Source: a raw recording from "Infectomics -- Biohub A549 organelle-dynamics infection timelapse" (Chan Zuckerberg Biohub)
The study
The archive collects 3D timelapses of live A549 human lung adenocarcinoma cells carrying fluorescent organelle reporters, uninfected or infected with Zika or dengue virus, imaged on the Mantis label-free and light-sheet microscope. With this marker there are 8 uninfected fields (wells B1, B3) and 8 dengue fields (wells B2, C2).

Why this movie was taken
It is one field of the dengue condition (MOI 5), not chosen for what it shows. Top panel: light-sheet fluorescence, green = G3BP1, a cytosolic protein that gathers in stress granules. A viral sensor (magenta) is listed, but this well shows only background there and its cells appear to lack it; no channel reports which cells are infected. Bottom panel: label-free phase of the same field, one plane. 0.177 µm per pixel; 125 frames, 10 min apart, 4.5 to 25.17 h after infection, taking the archive's 'hours post perturbation' as the first frame. Virus addition is not filmed. Fluorescence is a projection that may not span the cells' whole depth, with fixed contrast and gamma 0.7; bright parts can saturate. Bleaching, drift and focus are uncorrected. Fields of one well may overlap.

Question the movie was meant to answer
Do the distribution and brightness of G3BP1, and the cells' shape and behaviour, change over these hours after adding dengue virus, and if so when and in which cells?

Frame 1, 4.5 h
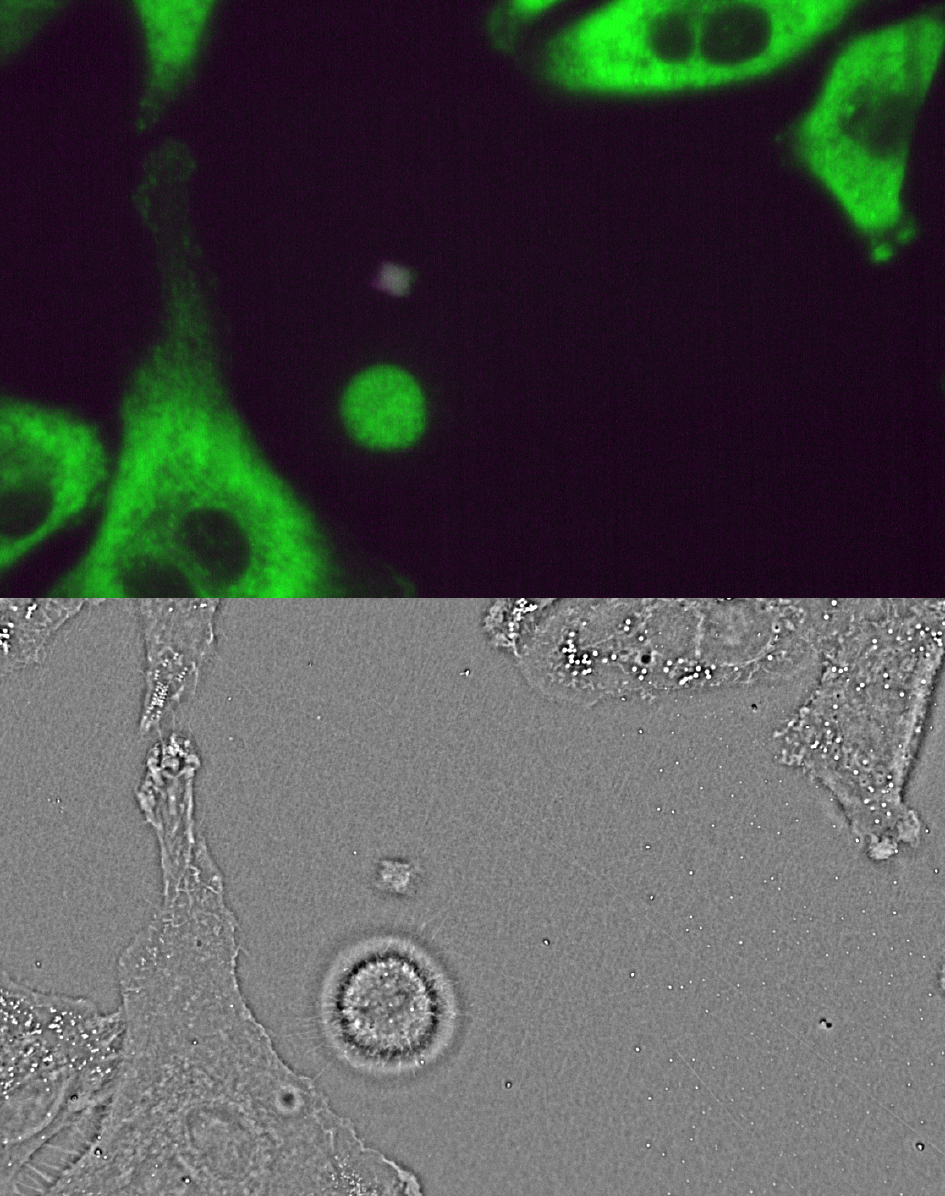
These are A549 lung epithelial-derived cells, sparsely spread and carrying tagged G3BP1, an RNA-binding protein that normally circulates in the cytosol. When stress kinases phosphorylate eIF2α, translation initiation stalls, ribosomes run off, and the exposed mRNA drives G3BP1 to condense into stress granules. Dengue RNA can activate the dsRNA sensor PKR, yet in infected Huh7 cells eIF2α phosphorylation stayed at basal levels and no granules were found, although host translation fell (PMC5225315); dengue noncoding RNA also binds G3BP1. The experiment therefore asks whether granules form, fail to form, or appear briefly; their absence would show neither that a cell is uninfected nor that it is translating normally.

At 4.5 h, probably around entry and early viral translation, the cells look unstressed by this measure: G3BP1 is diffuse, excluded from nuclei and without clear cytoplasmic foci. It fades along the lower cell's long, thin process, probably because little cytosol lies there. The small bright knobs at the right-hand cell's tip match protrusions in phase, so they are more likely pockets of cytoplasm than granules. The upper cell and the lower cell each seem to hold two nuclei, perhaps from failed cytokinesis.

One cell is round, with fine fibres radiating from it and G3BP1 filling it without a nuclear shadow. It could be in mitosis, poorly attached or dying; whether it divides or respreads will help decide.

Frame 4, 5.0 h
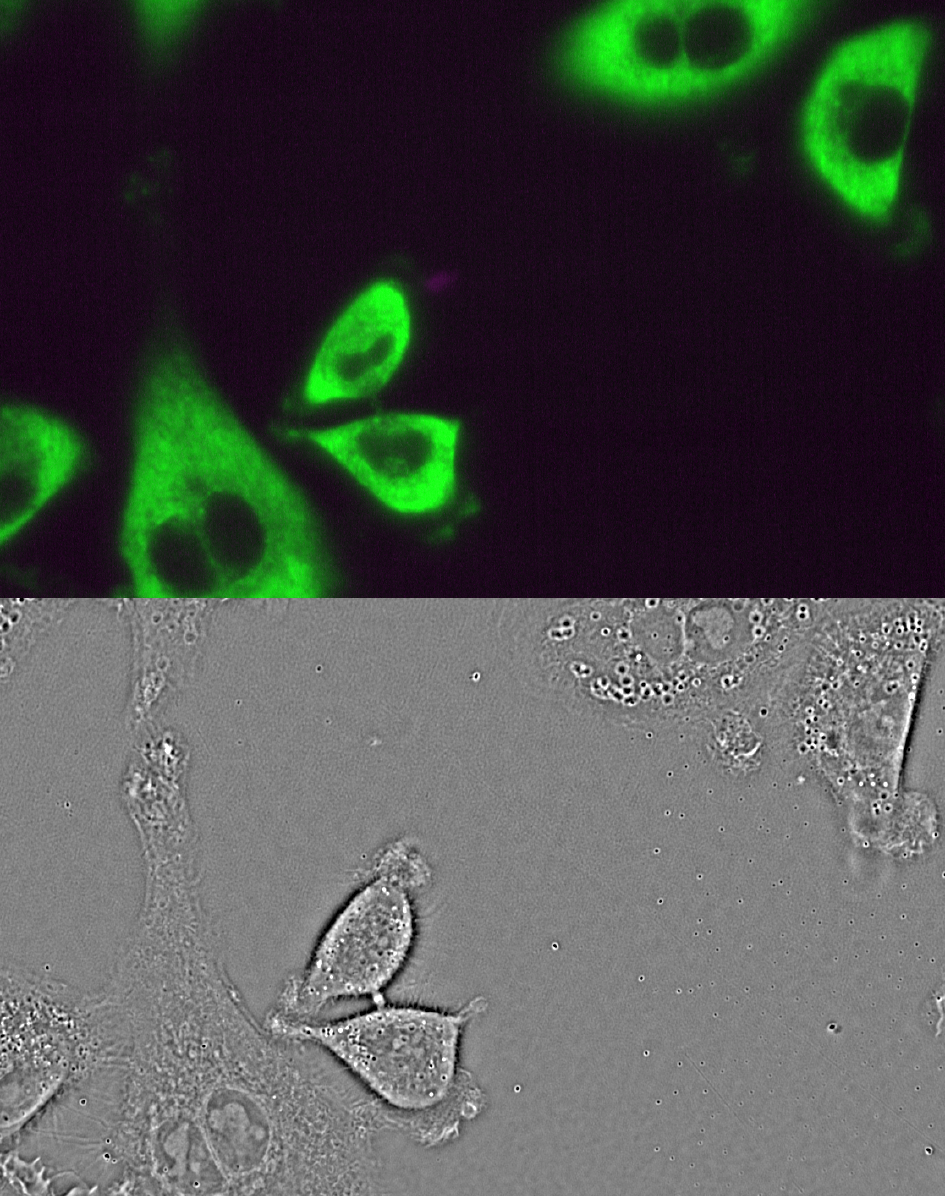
The round cell was in mitosis, which settles the earlier question: it split within ten minutes into two blebbing daughters that are now flattening and pushing out ruffled edges. A short bridge with a dense knot still links them in phase, most likely the midbody awaiting abscission. Its fibres were therefore probably retraction fibres, which hold a rounded mitotic cell to its substrate.

G3BP1 filled the cell when the nuclear envelope was presumably open. A faint nuclear shadow appears in each daughter by 4.8 h and is sharper now, as expected when envelopes re-form and keep this protein in the cytoplasm. The daughters look brighter, but they are still compact and thick, so this need not mean more G3BP1.

No cell shows convincing stress granules. The right-hand cell's bright knobs have given way to a dim, ruffled protrusion, supporting the cytoplasm reading. The lower cell's process persists in phase, so its fading G3BP1 signal probably reflects focus rather than retraction.

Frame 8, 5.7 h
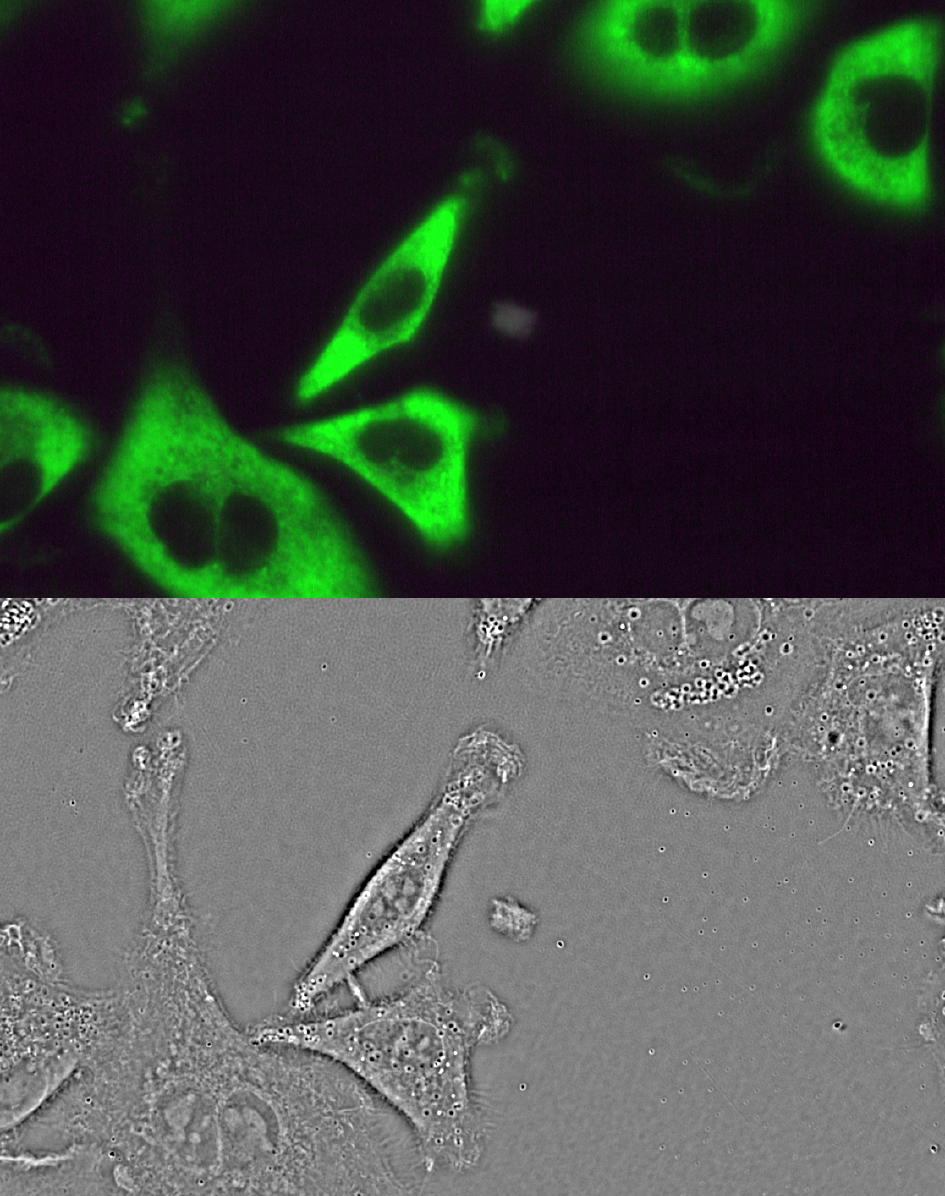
The two daughters are leaving mitosis and becoming migratory interphase cells. The upper one has stretched into a spindle with a ruffled leading edge pointing away from its sister, while the lower one is flatter and ruffles on several sides, so probably has no settled front. A thin, straight bridge still links them in phase, so abscission is probably not complete.

Their G3BP1-free nuclei grow from irregular, crescent-like shadows into smooth ovals, and nucleolus-like bodies show in phase. This fits chromatin decondensing and nuclei swelling through import. G3BP1 is brightest at the upper daughter's ends but smooth, probably because cytoplasm is thicker there.

In the upper binucleate cell, scattered refractile vesicles or droplets gather beside the nuclei by 5.5 h, and a ruffled lamella spreads beyond them by 5.7 h. Transport toward the cell centre could do this, but one phase plane cannot exclude depth changes. The lower binucleate cell's process thins while its tip stays put, so some cytoplasm may be withdrawing. No cell shows clear stress granules.

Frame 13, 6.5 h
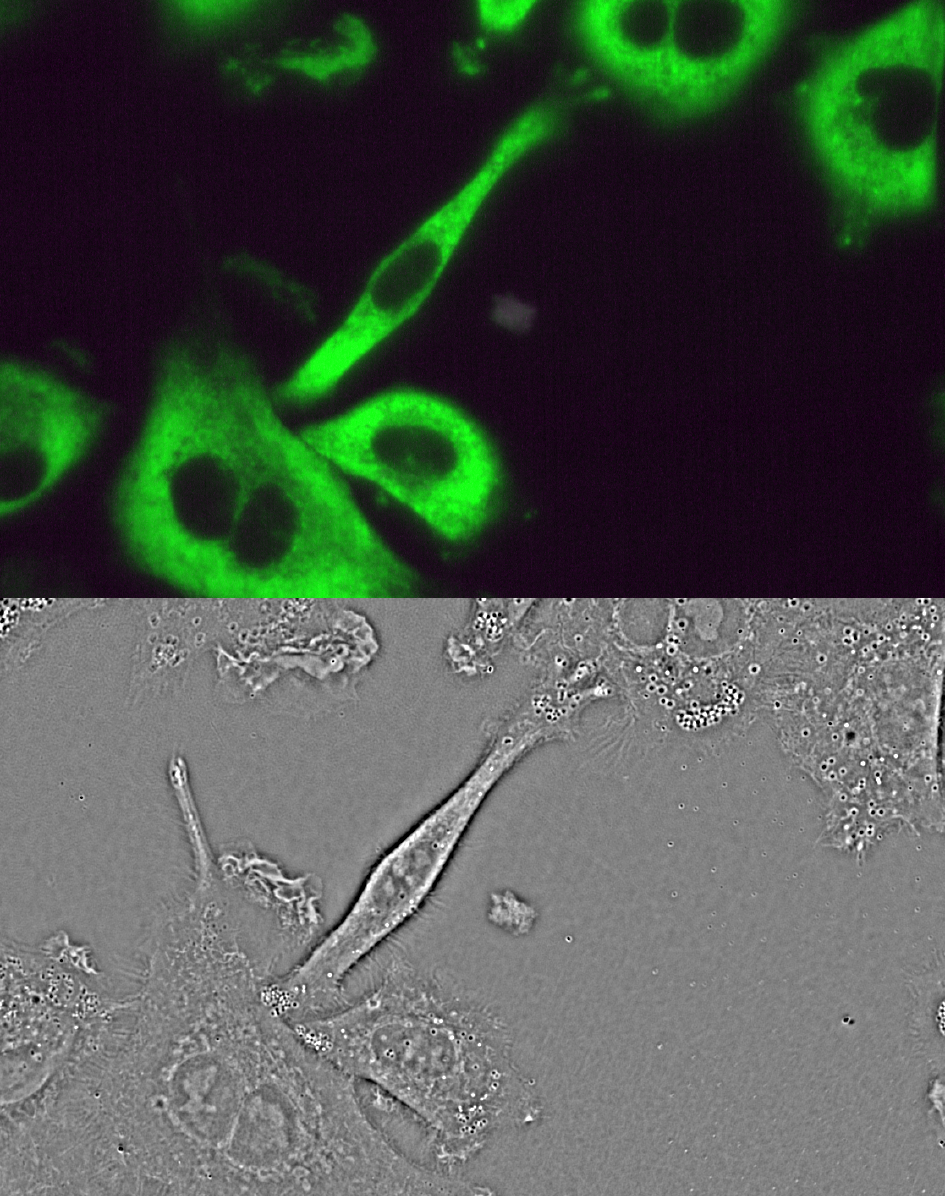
The two daughters have probably finished separating: their bridge is still clear at 6.0 h, shrinks to a stub by 6.3 h and is no longer visible at 6.5 h. Abscission fits, though a bridge that broke or left the focal plane would look similar. The upper daughter has lengthened until its front reaches the upper binucleate cell, while its rear stays near its sister, so traction at the front seems to outpace release of the rear. The lower daughter draws in its tail and becomes more rounded.

The lower binucleate cell is redirecting its protrusion. A small ruffle at the base of its process at 5.8 h grows into a broad lamella, probably driven by branched actin, as the process thins to a spike. This strengthens the case for withdrawing cytoplasm. The upper binucleate cell's lamella, by contrast, collapsed.

G3BP1 remains diffuse in cell bodies. Its bright patches near the right-hand and upper cells match ruffles in phase, so they are not convincing stress granules.

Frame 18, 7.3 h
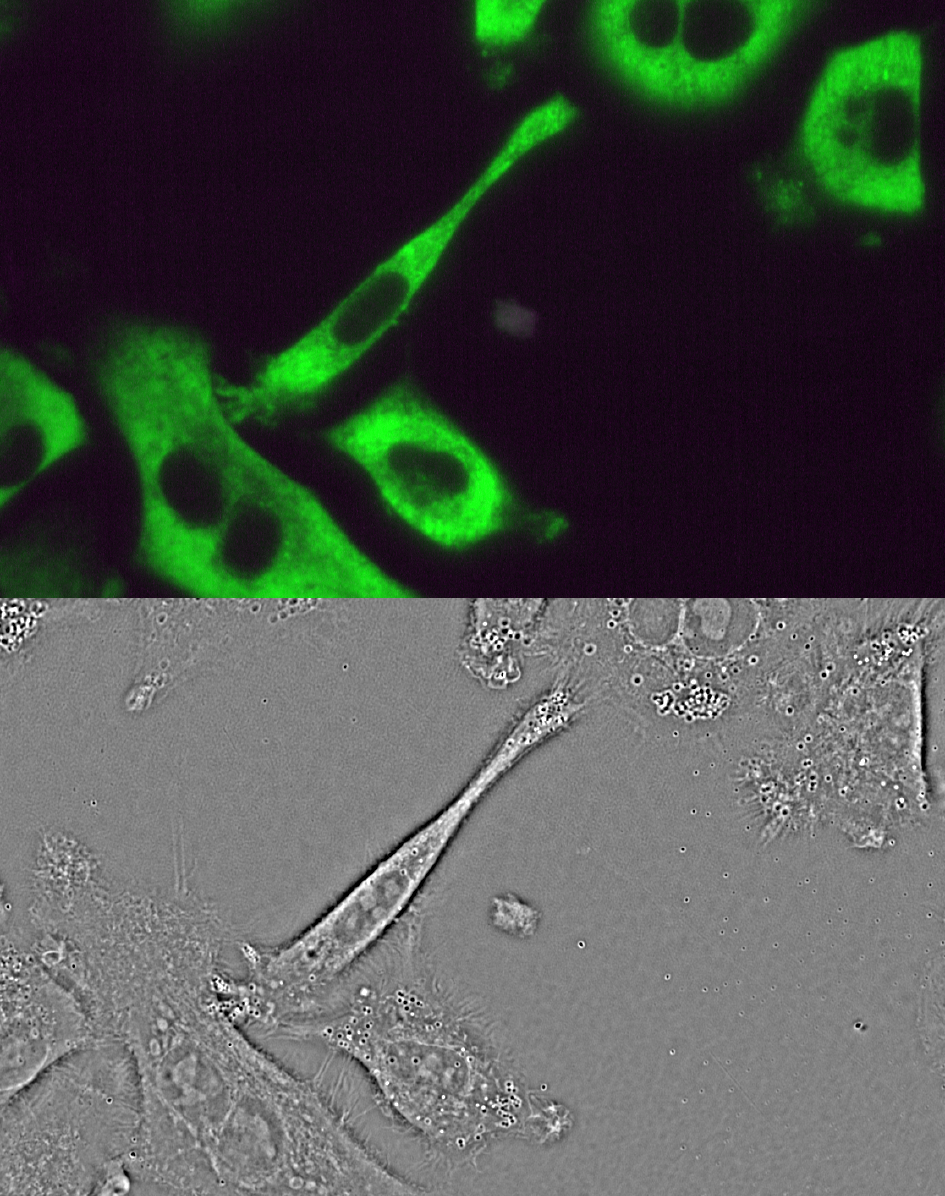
The upper daughter appears to be reversing its polarity after its front reached the upper binucleate cell. That tip stops advancing and narrows, while ruffles build at its former rear from 6.8 h and its nucleus and bulk of G3BP1-filled cytoplasm shift that way. Contact inhibition of locomotion could explain this: contact dampens Rac-driven protrusion at the old front, and actin assembles at the opposite end. A spontaneous reversal is also possible. The lower daughter is now polarising away from its sister, with a new ruffle at its far end by 7.2 h.

The lower binucleate cell has completed its redirection. Its spike is gone by 6.7 h, with fine lines, probably retraction fibres, left nearby, and its lamella sweeps toward the neighbouring cell on its far side. G3BP1 then fills more of that end as cytoplasm follows.

The right-hand cell's large G3BP1-containing ruffle at 7.2 h shrinks within ten minutes. G3BP1 stays diffuse, without convincing granules, so these remodelling cells show no detectable stress-granule response.

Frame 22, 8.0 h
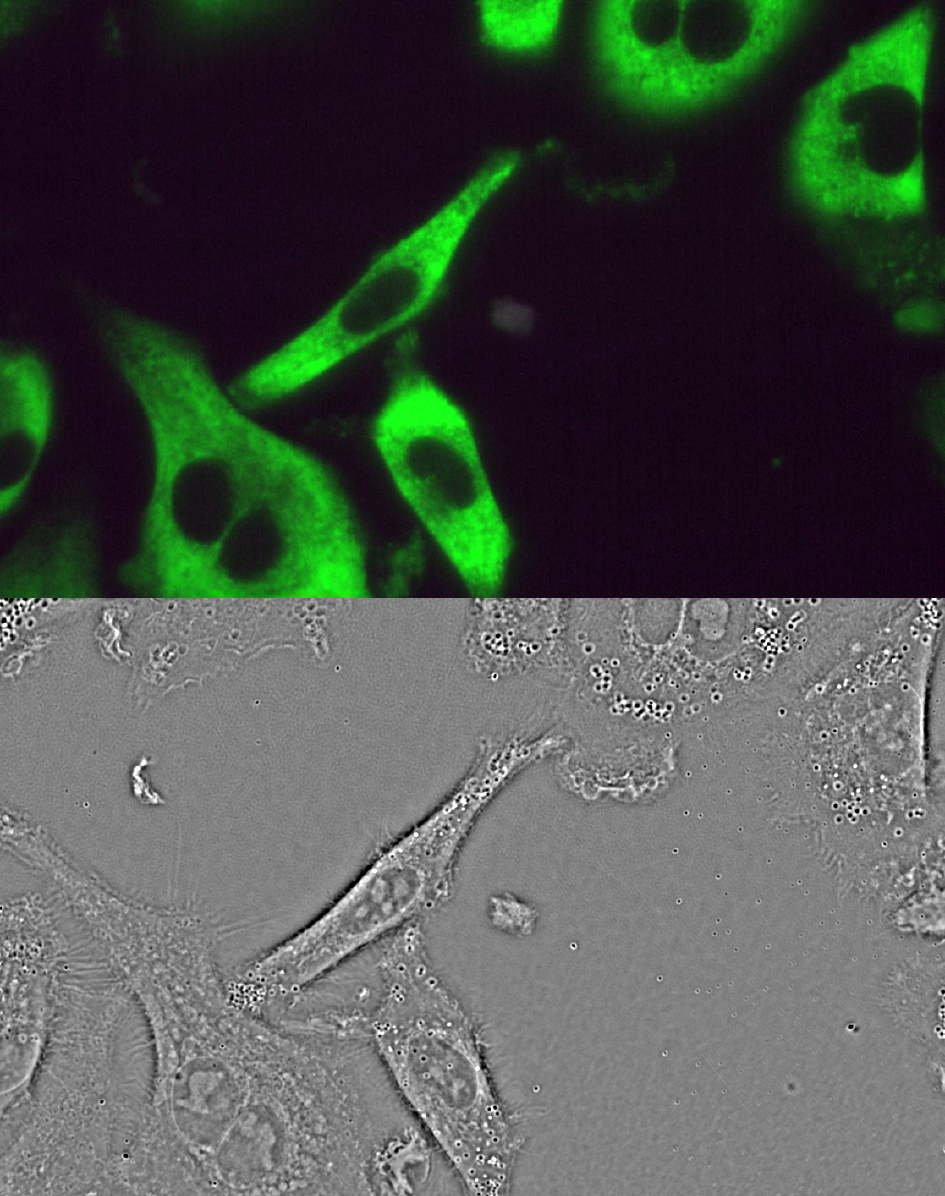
The upper daughter has not kept its reversed polarity. Its new ruffle beside the lower binucleate cell is gone by 7.5 h and that end becomes blunt, while its old front retracts, leaving fine fibres. That old front ruffles again from 7.7 h and reaches forward at 7.8 h. Inhibition at both contacts could explain this, but so could competing fronts in a cell without stable polarity. The broad fan beside its tip at 8.0 h lies under the upper binucleate cell's arc of droplets, so it is more likely that cell's own lamella than the daughter's front.

The lower daughter releases its pointed tail between 7.7 and 7.8 h, probably as myosin tension overcomes weakening adhesions. It then elongates and sends a protrusion to its sister. G3BP1 is brightest at that end but smooth, so thick, contracted cytoplasm is likelier than condensation.

The lower binucleate cell draws its far end into a narrower process and rounds its opposite flank. The upper binucleate cell's clustered droplets spread around its margin, so their earlier gathering was reversible. No cell shows convincing stress granules.

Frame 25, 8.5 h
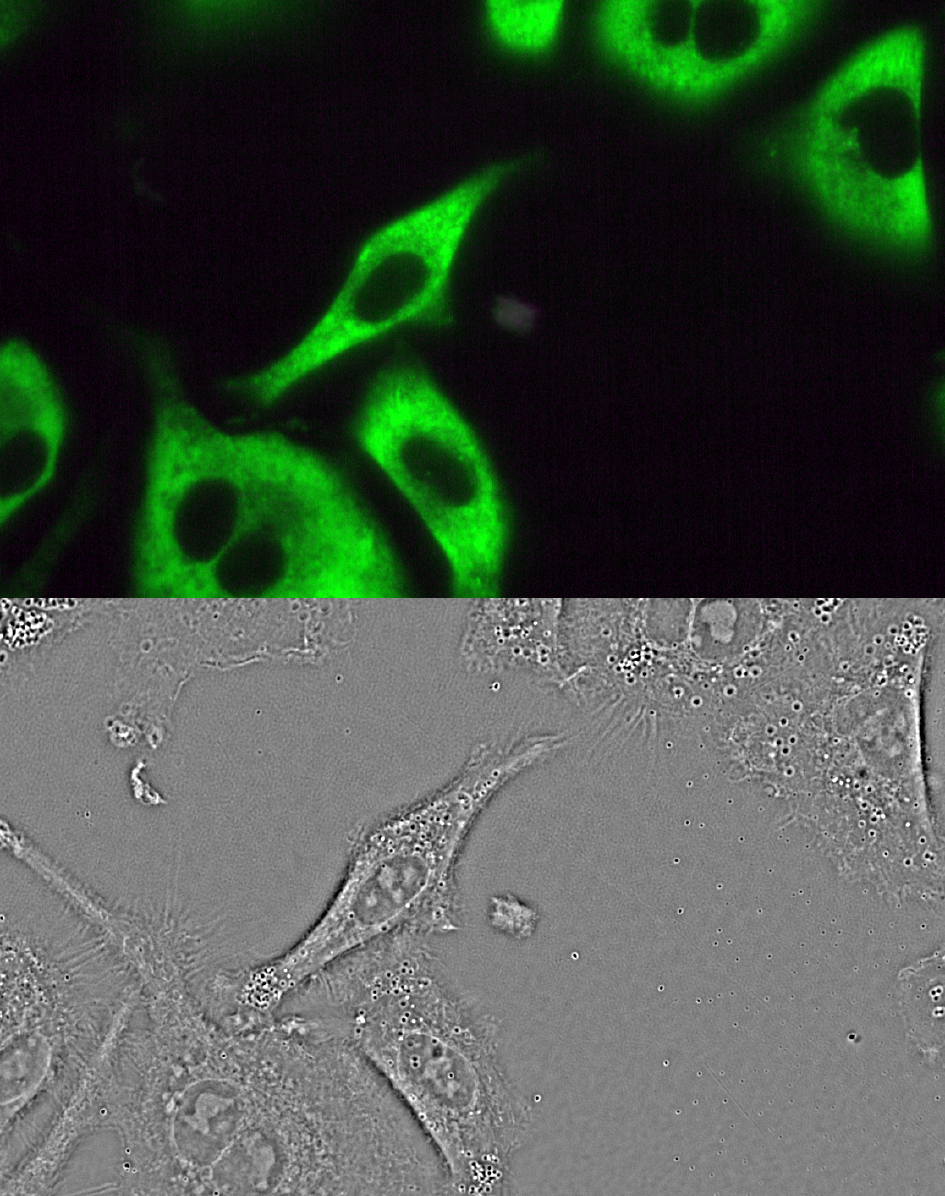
The cells keep exchanging short-lived fronts. The upper binucleate cell's fan breaks into two lobes by 8.2 h and is gone by 8.3 h, leaving retraction fibres that radiate from that cell's edge. The cell's droplets bunch there as the edge withdraws, then disperse by 8.5 h. The upper daughter's tip runs past the collapsing fan as a thin strand.

The upper daughter ruffles on one flank at 8.2 h and on the other by 8.3 h. The second becomes a small G3BP1-containing lamella as the cell's middle widens, so protrusive activity at its sides is now competing with its two ends.

The lower daughter's bright G3BP1 cap fades and evens out as thin lamellae spread around it, supporting thick, contracted cytoplasm over condensation. The lower binucleate cell thins its far process to a strand and advances its opposite flank toward this daughter, probably moving cytoplasm forward. No cell shows convincing stress granules.

